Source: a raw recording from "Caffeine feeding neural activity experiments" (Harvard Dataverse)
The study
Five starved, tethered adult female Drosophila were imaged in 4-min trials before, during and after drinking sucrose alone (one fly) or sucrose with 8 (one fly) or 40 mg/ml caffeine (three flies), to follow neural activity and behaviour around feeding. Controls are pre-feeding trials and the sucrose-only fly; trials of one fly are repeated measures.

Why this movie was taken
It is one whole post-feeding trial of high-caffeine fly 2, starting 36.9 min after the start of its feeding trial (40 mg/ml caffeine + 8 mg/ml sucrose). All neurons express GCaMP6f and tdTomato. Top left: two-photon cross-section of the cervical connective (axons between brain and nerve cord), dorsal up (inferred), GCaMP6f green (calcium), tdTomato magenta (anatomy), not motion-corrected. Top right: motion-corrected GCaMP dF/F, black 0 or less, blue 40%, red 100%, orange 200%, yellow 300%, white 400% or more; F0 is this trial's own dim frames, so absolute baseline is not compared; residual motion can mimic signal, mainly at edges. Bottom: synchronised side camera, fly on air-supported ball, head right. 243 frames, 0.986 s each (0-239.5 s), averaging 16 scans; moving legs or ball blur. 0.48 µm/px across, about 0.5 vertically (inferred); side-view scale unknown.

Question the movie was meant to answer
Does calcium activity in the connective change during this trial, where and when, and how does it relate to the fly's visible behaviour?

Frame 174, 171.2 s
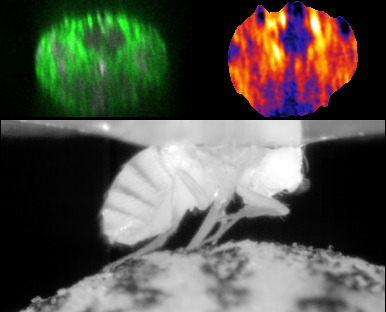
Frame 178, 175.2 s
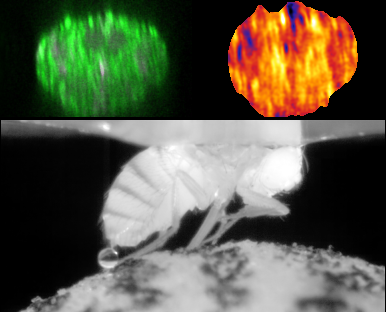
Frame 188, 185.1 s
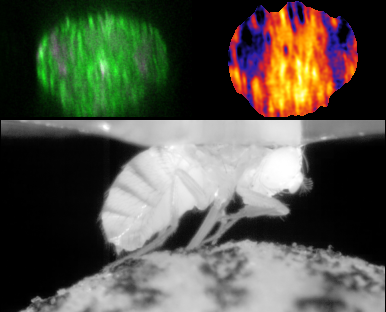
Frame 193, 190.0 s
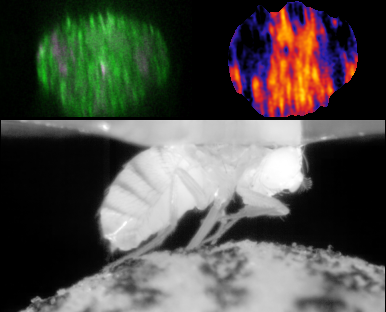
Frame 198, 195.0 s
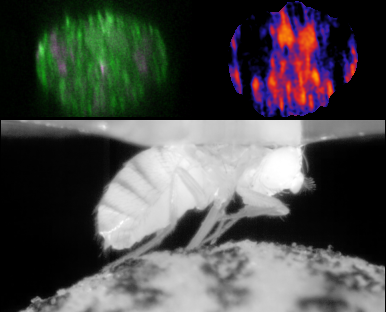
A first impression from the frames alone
An ordered calcium event moves from flanks to core around excretion, and the two compartments are nearly complementary. Seen: at 170-171 s the flanks are bright around a sharply bounded dark midline and ventral core. By 175-177 s almost everything is bright. By 184-190 s the core is bright while the dorsolateral flanks are near zero, and the core then fades smoothly over roughly 20 s. Known: GCaMP6f decays much faster than this, so calcium entry or release must continue or clearance must be slow. Inference: the sharp border suggests two axon classes recruited in sequence, for example descending drive followed by ascending hindgut or abdominal feedback, rather than diffusion across neighbours. Caffeine-driven store release or a spreading ionic disturbance would also give slow, widespread calcium. The fly still moves its labellum and abdomen, which argues against a general collapse of nervous function. The background does not predict this event.

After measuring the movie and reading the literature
Published caffeine wave, here coinciding with excretion
About 40 minutes after a starved fly drank strong caffeine, one large calcium wave crossed its neck nerve bundle, flanks before core and giant fibres peaking last; the authors already published such waves and their order, and only this one overlap with a drop of excretion is not mentioned in the paper text I searched.

Untested or adverse first. This is one wave and one droplet in one fly; no other late high-caffeine movie was available, excretion without a wave could not be scored, and nothing here tests cause. Two measurements go against a strict ordered recruitment: first departures from baseline are nearly simultaneous (167.6-169.6 s), and the giant-fibre profiles do not rise after the ventral core, only peak later. A third goes against feedback from expulsion: core signal has begun to rise before or as the droplet appears.

What is seen is nevertheless clear. Half-rise moves from dorsolateral (167-168 s) to lateral (169-170 s) to core and giant-fibre profiles (173-174 s). Peaks follow from 172 s in the flanks to 180 s in the core and 183-184 s in the giant-fibre profiles, whose signal persists to the end. Mean dF/F reaches 164%, with up to 85% of pixels above 100%.

Could processing have made it? One-second averaging (16 scans) limits timing to about 1 s and cannot create a 5-12 s order. The display clips up to 14% of core pixels at peak, so amplitude is a lower bound. F0 from dim frames scales amplitude but not the time of a region's peak. Axial blur can mix neighbours and soften borders. Registration drift is small, red corrected for bleed-through stays at 0.98-1.03 of its pre-wave level, and green/red gives the same order.

Flanks and core are not complementary: they overlap at 175 s and their maps are uncorrelated. The ventral border is graded and the other borders give mixed results, so neither a diffusing front nor discrete axon classes is established.

None of four other movies (unfed, sucrose, low caffeine, high caffeine at 25 min) has such a wave, even with vigorous running. That agrees with Hermans et al. (PMC9411199), who report large waves only in high-caffeine flies more than 29 min after feeding, ordered dorsomedial, dorsolateral, ventral, giant fibres, with prolonged giant-fibre activity. They leave the cause open between store release and profound firing. The finding is therefore already in the source paper.

What remains is a detail: the droplet at 171.6 s and labellum withdrawal fall within the wave, and abdominal movement is about a third of its earlier level afterwards. An event of this size may simply drive gut and proboscis muscles; emptying may itself quieten the abdomen. Larval anal stretch sensing makes feedback conceivable, and locust work argues against spreading depolarization within connectives, but neither was tested. Aligning every recorded wave and droplet in late high-caffeine trials would settle whether the two are linked.

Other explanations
1. Descending drive then ascending hindgut or abdominal feedback (first reader). For: core half-rise (172.8-174.1 s) follows the first visible droplet (171.6 s) by 1-2.5 s. Against: core rise starts before or with the droplet (20% at 169.2 and 172.3 s); giant fibres are descending but belong to the late group; the paper reports the same order without mentioning excretion. Gut movement before the visible droplet could still give feedback. No axon identities. About 10% as main cause.
2. Spreading ionic disturbance. For: graded ventral front; flank undershoot and lasting drop in abdominal movement. Against: near-simultaneous first departure; 3-4 um/s across the section v 1.8 mm/min (30 um/s) in locust, though geometry differs; the locust paper says it is confined to neuropil and does not enter connectives. Axons could show effects of an event elsewhere. About 20%.
3. Caffeine release of internal stores. For: slow, widespread signal. Against: the authors call it perhaps unlikely after ingestion. Untested. About 20%.
4. Motion, focus, bleed-through or display artefact. Against: bleed-corrected red is flat (0.98-1.03) and G/R gives the same order. Below 2%.
5. Ordinary locomotor activity. Against: an unfed running fly reaches 56% mean dF/F and 9% of pixels above 100%. Below 2%.

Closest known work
PMC9411199 (opened; source; nearest): same wave, dose, timing, regional order and giant-fibre persistence. Left as new in the text searched: coincidence with a droplet and labellum withdrawal (1 event), flank undershoot, lower abdominal movement afterwards.
PMC4244571 (opened, passages): larval defecation uses sequentially active motor neurons and an anal stretch sensor; larvae, 38 s cycle, not the connective.
PMC5579280 (opened, passages): locust spreading depolarization at 1.8 mm/min, said not to propagate into connectives; different trigger and recording.
PMC3236231 (not opened, abstract): repeated loss of potassium balance in fly brain after ouabain or anoxia; lead only.
PMC10076225 (not opened, abstract): ascending neurons convey behavioural state; background only.

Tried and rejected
Focus shift or bleed-through as cause (rejected). Strict complementarity (not supported). A sharp step at every border (not supported; step and line each win at some borders). My own earlier statement that the core follows the droplet: true of half-rise, not of first rise. Giant fibres recruited last: true of peak, not of half-rise. Continued movement as evidence against failure: weakened, abdominal movement falls to about a third. Droplet detector on other movies: not selective, inconclusive. Literature searches found nothing closer than the source.

